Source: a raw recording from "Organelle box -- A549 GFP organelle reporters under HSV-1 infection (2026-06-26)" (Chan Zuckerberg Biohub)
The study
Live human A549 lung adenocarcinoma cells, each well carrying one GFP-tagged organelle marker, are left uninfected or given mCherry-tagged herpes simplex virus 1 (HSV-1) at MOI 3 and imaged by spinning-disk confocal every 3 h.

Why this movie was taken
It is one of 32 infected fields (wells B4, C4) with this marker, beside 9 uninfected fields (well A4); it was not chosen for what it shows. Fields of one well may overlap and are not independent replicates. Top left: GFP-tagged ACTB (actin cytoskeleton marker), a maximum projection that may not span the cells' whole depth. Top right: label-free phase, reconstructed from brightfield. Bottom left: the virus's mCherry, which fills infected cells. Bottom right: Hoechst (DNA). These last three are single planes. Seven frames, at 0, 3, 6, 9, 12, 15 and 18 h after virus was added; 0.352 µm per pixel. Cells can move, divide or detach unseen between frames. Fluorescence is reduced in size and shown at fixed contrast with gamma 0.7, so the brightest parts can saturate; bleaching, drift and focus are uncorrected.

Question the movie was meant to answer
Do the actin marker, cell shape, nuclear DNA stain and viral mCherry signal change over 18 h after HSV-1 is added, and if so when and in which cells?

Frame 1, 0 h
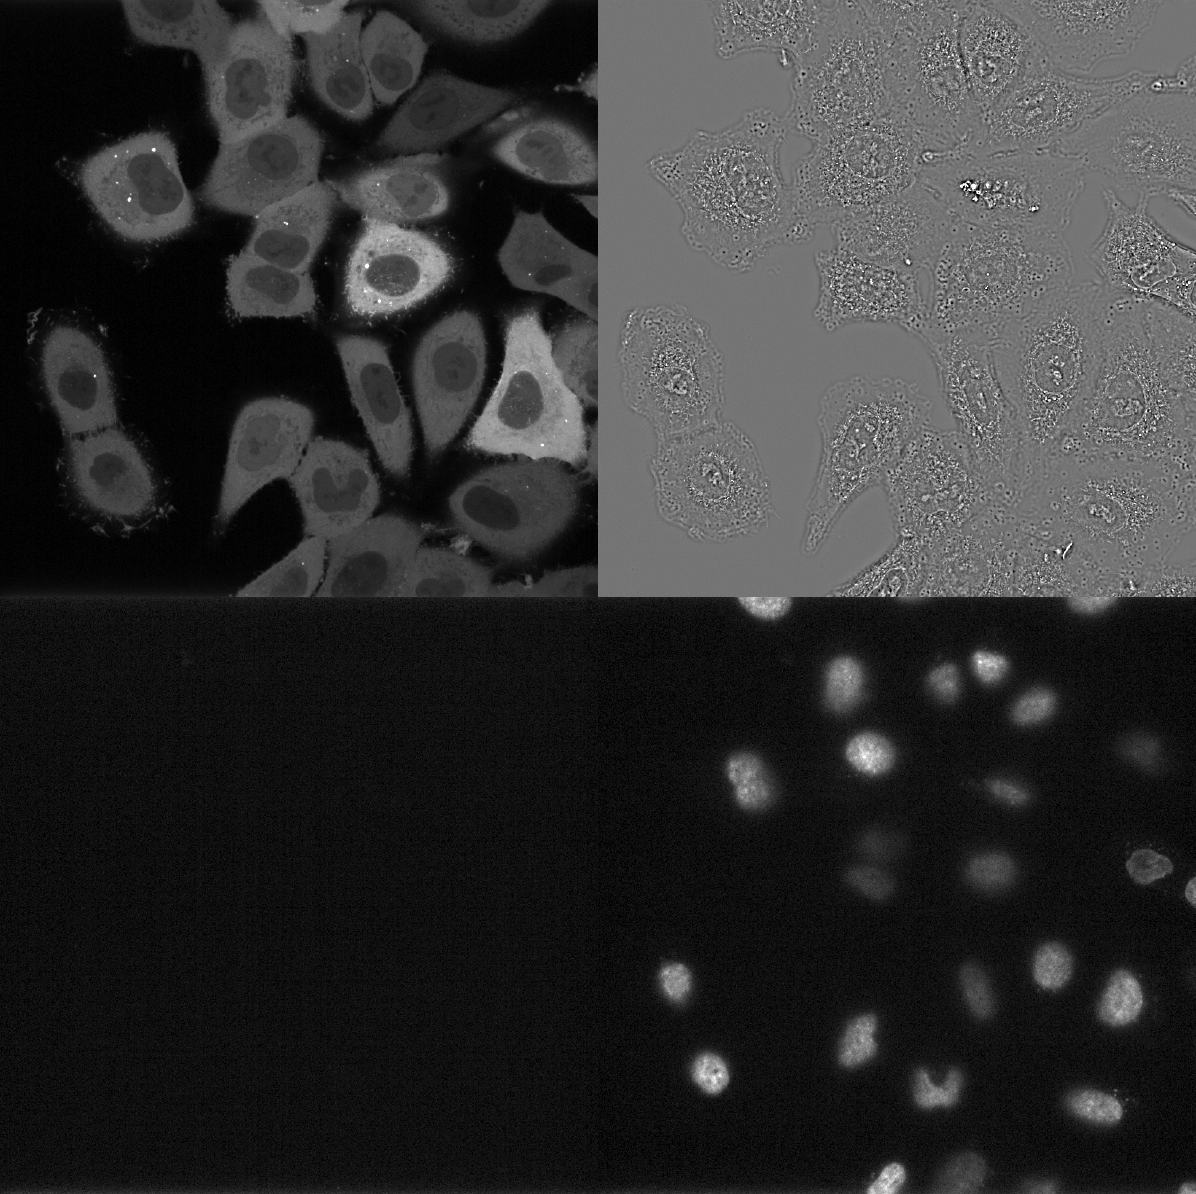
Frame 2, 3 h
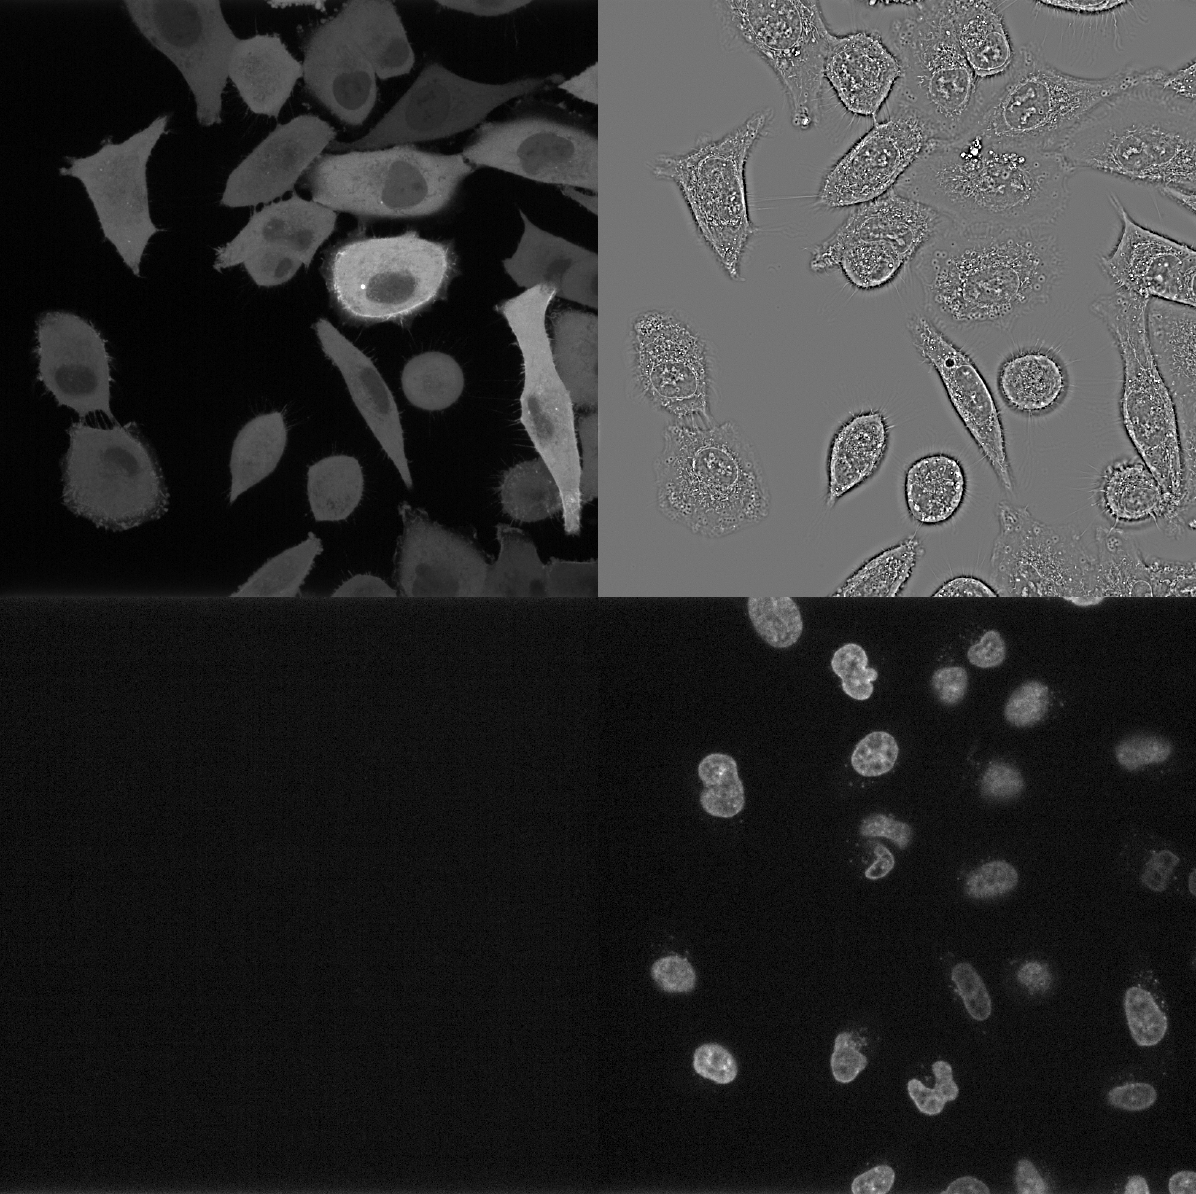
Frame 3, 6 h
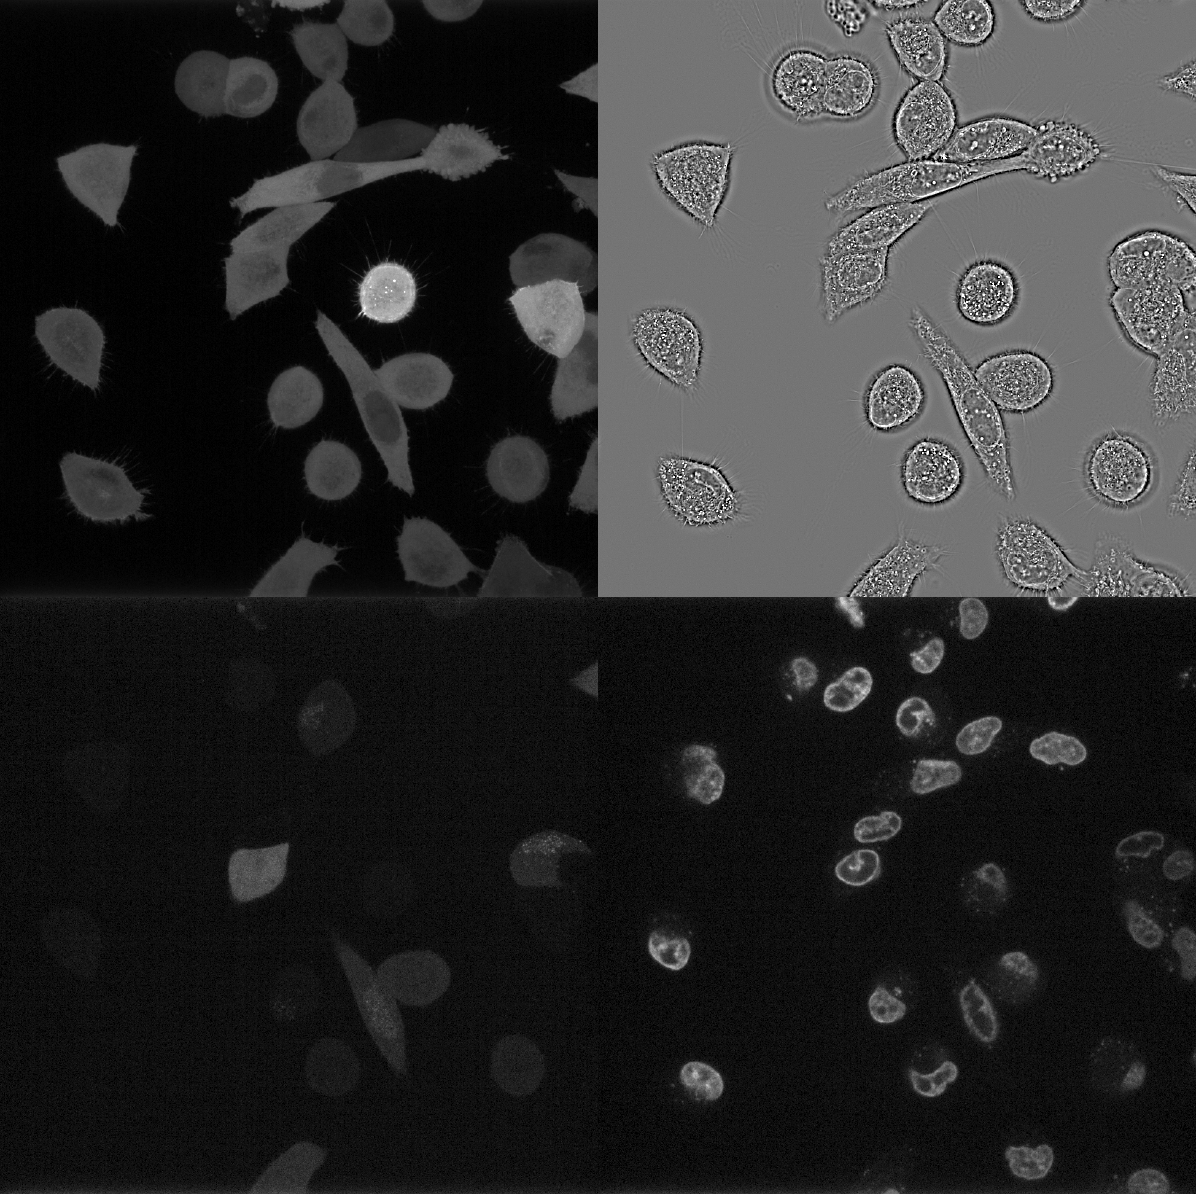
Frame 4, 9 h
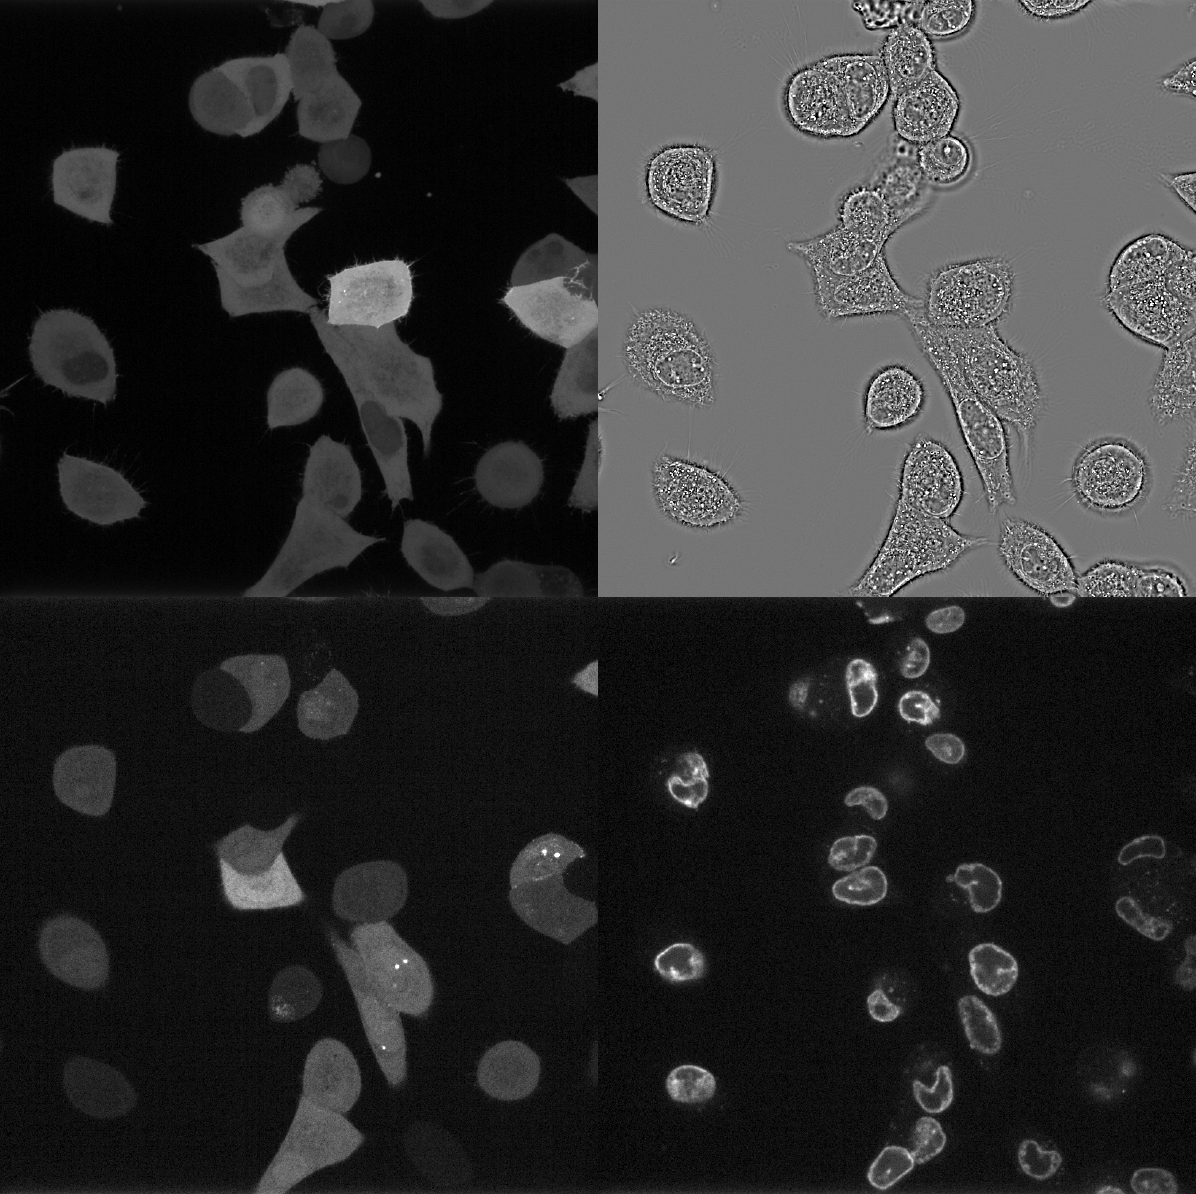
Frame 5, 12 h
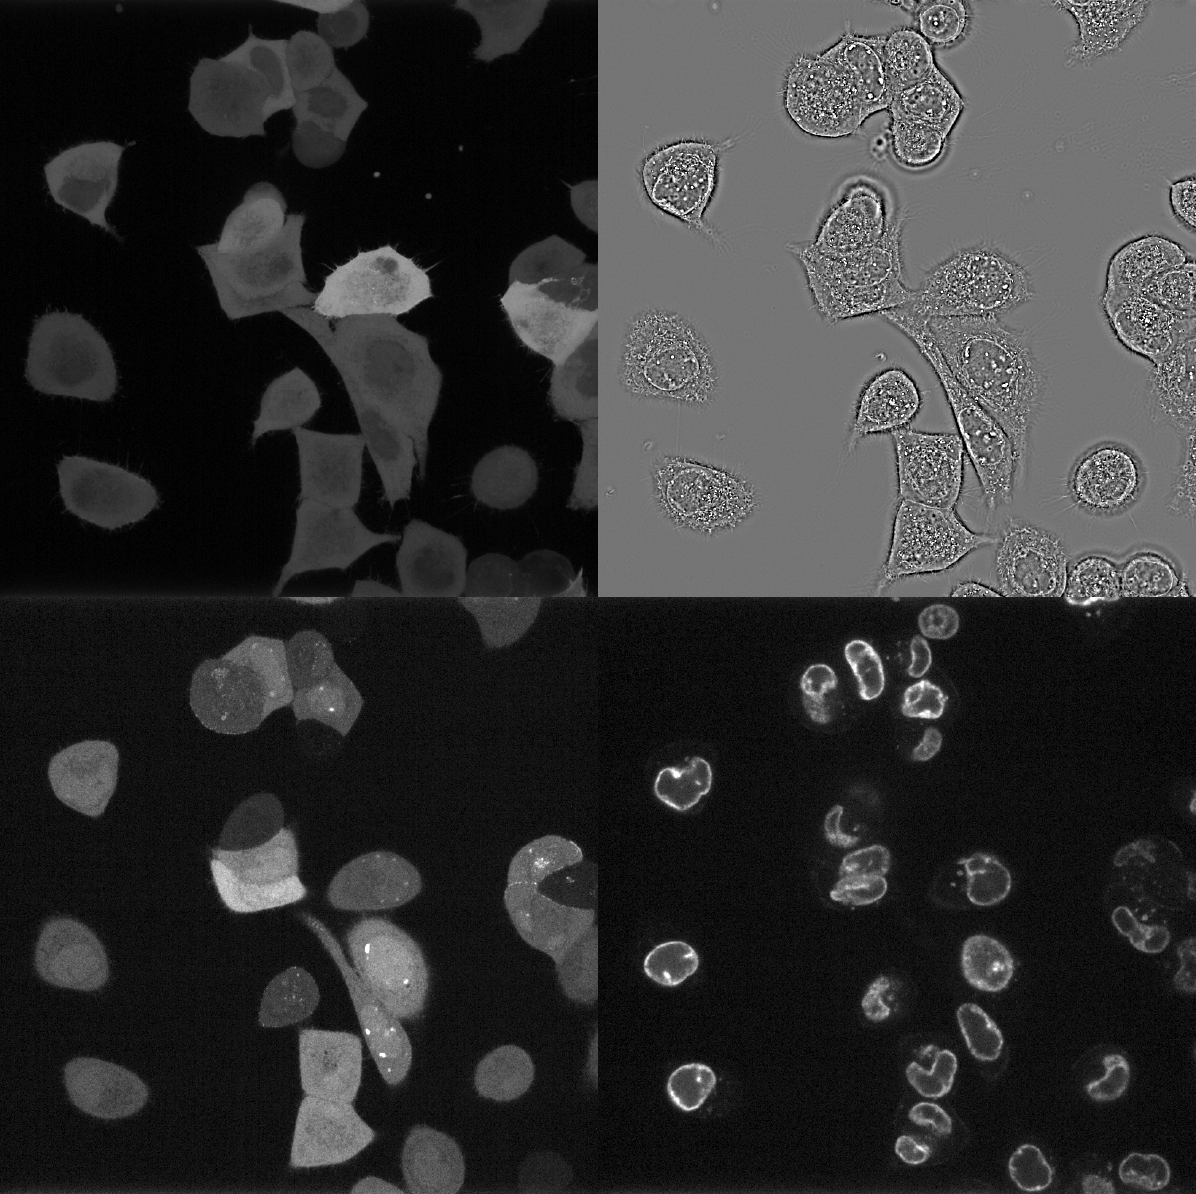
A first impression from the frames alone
Cells contract before any viral reporter, then several respread while expressing viral mCherry. Seen: cells retract by 3 h and GFP-ACTB cover falls from about 53% to 27% at 6 h, while mCherry is absent at 0-3 h. At 9-12 h several mCherry-positive cells flatten again and re-form straight borders. The notes report that uninfected fields only spread. Known: HSV-1 usually causes progressive rounding. Inference: a transient early trigger (entry signalling, tegument protein, immediate-early product or an inoculum component) raises contractility or weakens adhesion, then wanes or is counteracted. Late contraction may be a separate event.

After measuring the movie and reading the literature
Infected cells shrink early; a few briefly respread
After herpes simplex virus is added, the area covered by lung cells falls by 3 h in all 4 infected fields measured and rises in both uninfected fields, and 3 of 8 single cells that could be followed from 6 h to 12 h or later then clearly flattened again while making viral red protein; the cause is untested.

No virus-free inoculum, inhibitor or faster imaging exists in this set, so cause and mechanism are untested.

Seen: uninfected A549 cells spread and divide, and GFP-ACTB cover rises from 51 to 93% and from 43 to 80% in two fields. In all four infected fields, from two wells, cover falls by 3 h, by 4 to 18 points. In the main field it goes from 55% to 43% at 3 h and 28% at 6 h. The label-free panel, a single plane, falls too; nuclear number holds at 23-27, and several thresholds agree. The maximum projection, halos or detachment therefore do not account for it, though halos may inflate the 0 h value.

Whether cells contract before the reporter is shown only at field level. In the main field no cell-shaped mCherry is visible at 3 h, and the same measurement finds it at 6 h. Two other fields have a very faint cell or two at 3 h. Cell by cell the evidence is weak: only 1 of 3 isolated tracks shrinks beyond the control range by 3 h. The isolated left pair grew to 3 h and the brightest ACTB cell was still spread. The largest loss comes between 3 and 6 h, as mCherry appears.

Respreading is real in 3 of 8 isolated cells followed from 6 to at least 12 h: gains of 117, 97 and 57%, with mCherry rising. Two are marginal (+26, +24%) and three show none. Five shorter tracks do not grow. The control range is -25 to +23% in four cells over one step. Two of the three clear cases are followed by a round cell again. Field cover recovers by 4 points in the main field, 3 in B4_14 and not in C4_0 or C4_2.

The best explanation is early cytopathic contraction from infection with a lagging reporter, then variable recovery. Hoechst moves towards the nuclear rim by 3 h in three of four infected fields, which fits, but focus confounds it and C4_2 is flat. An inoculum effect is not excluded. Contractility, adhesion loss and the trigger are inference.

The record reports none of this. The nearest paper opened is on vaccinia, whose cells contract by ROCK signalling at about 3 h 40 min and then respread. HSV-1 holotomography found no volume oscillation, with sampling at 0 and 8-16 h. HSV-1 F-actin rises at 6 h and falls by 12 h. What remains new is small: three HSV-1-infected A549 cells with contraction and clear respreading. Tracking the remaining fields, with a virus-free inoculum, would decide it.

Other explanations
1. Inoculum, medium or handling effect in wells B4 and C4: about 20%, not excluded. For: the fall is seen in both infected wells by 3 h, and the record lists no mock inoculum. Against: the wells go on to widespread mCherry and nuclear change, and C4_2 cover keeps falling slowly to 18 h (55.5 to 52.4% from 9 h).
2. Display, projection or focus artefact: under 5% as a full account of contraction. The GFP is a maximum projection that may miss thin edges, and 0 h has halos and a blurred Hoechst plane, so 0 h area may be inflated. Against: thresholds 12-45 and the single-plane phase panel agree, and controls with the same halos rise. A taller rounded cell has a smaller footprint in a projection, but that is the shape change itself. For respreading, dimming GFP would hide gains, not make them.
3. Mitotic rounding and respreading: under 5% for the field fall; about 15% for single round cells such as the ACTB and C4_0 cells. For: controls contain dividing pairs. Against: each was followed by one cell, not two.
4. Cells moving in, merging or overlapping: about 30% as the source of the small field-level rebound. For: cells aggregate. Against: the counted cells are isolated or, for the ACTB cell, separable by brightness.
5. Ordinary shape fluctuation, not a programmed recovery: about 50% for respreading. For: 5 of 8 cells show a marginal gain or none, control cells vary by -25 to +23% in 3 h, and two of the three clear cells are round again later.

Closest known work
Nearest: PMC5425256 (passages read). Vaccinia in HeLa contracts cells by ROCK signalling, maximal at about 3 h 40 min, then cells respread as the early protein F11 is lost. Same sequence, similar timing; different virus and cell. Left as new: only that 3 of 8 trackable HSV-1-infected A549 cells contract and then clearly respread, with no mechanism.

PMC6249643 (passages read): label-free holotomography. Vaccinia gives shrinkage and dilation; HSV-1-GFP (MOI 10, HeLa) shows cytopathic effect from 8-10 h and no volume oscillation. This speaks against a cycle in HSV-1, but its HSV-1 times were 0 and 8-16 h, and volume is not spread area.

PMC13431605 (passages read): HSV-1 F-actin up 47% at 6 h, down 46% at 12 h, linked to US3. Similar timing, measured by phalloidin flow cytometry, not cell area.

PMC8500954 (passages read): HSV-1 doubles active RhoA in trabecular meshwork cells, assayed at 12 h. Later time, other cell type.

PMC10385634 (passages read): ICP4-linked Rap1b, Rac1/Cdc42 and cofilin remodelling in corneal cells from about 6 h; no contract-and-respread course in passages read.

PMC5850386 (review, passages read): cites biphasic F-actin (Xiang 2012) and KSHV-TK Rho-mediated contraction (Gill 2015), neither opened.

PMC5086611 (passages read): US3-dependent stress-fibre breakdown in EHV-1.

PMC3698045 (passages read): A549 with HSV-1; differences seen by phase at 12 and 24 h, data not shown.

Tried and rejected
- Cover per nucleus: discarded; the fixed Hoechst threshold lost ring-like nuclei. Otsu counts from a check used instead.
- Automatic tracking: few long tracks because cells touch, none in A4_4, and only one 3 h step for each A4_3 cell, so the control range is thin (4 cells).
- A large C4_0 cell (4906 px at 6 h, 9613 at 9 h) was not counted as respread: the tracker did not link it, and it shows two nuclei, so division failure or overlap is possible.
- Whether cells with earlier mCherry contract earlier: not testable at 3 h spacing with touching cells.
- mCherry threshold at 0-3 h: false-positive floor up to 0.30, so very faint expression is not excluded.
- Hoechst rim/centre as an infection clock: confounded by focus and by rejection of irregular nuclei; C4_2 was flat at 3 h.

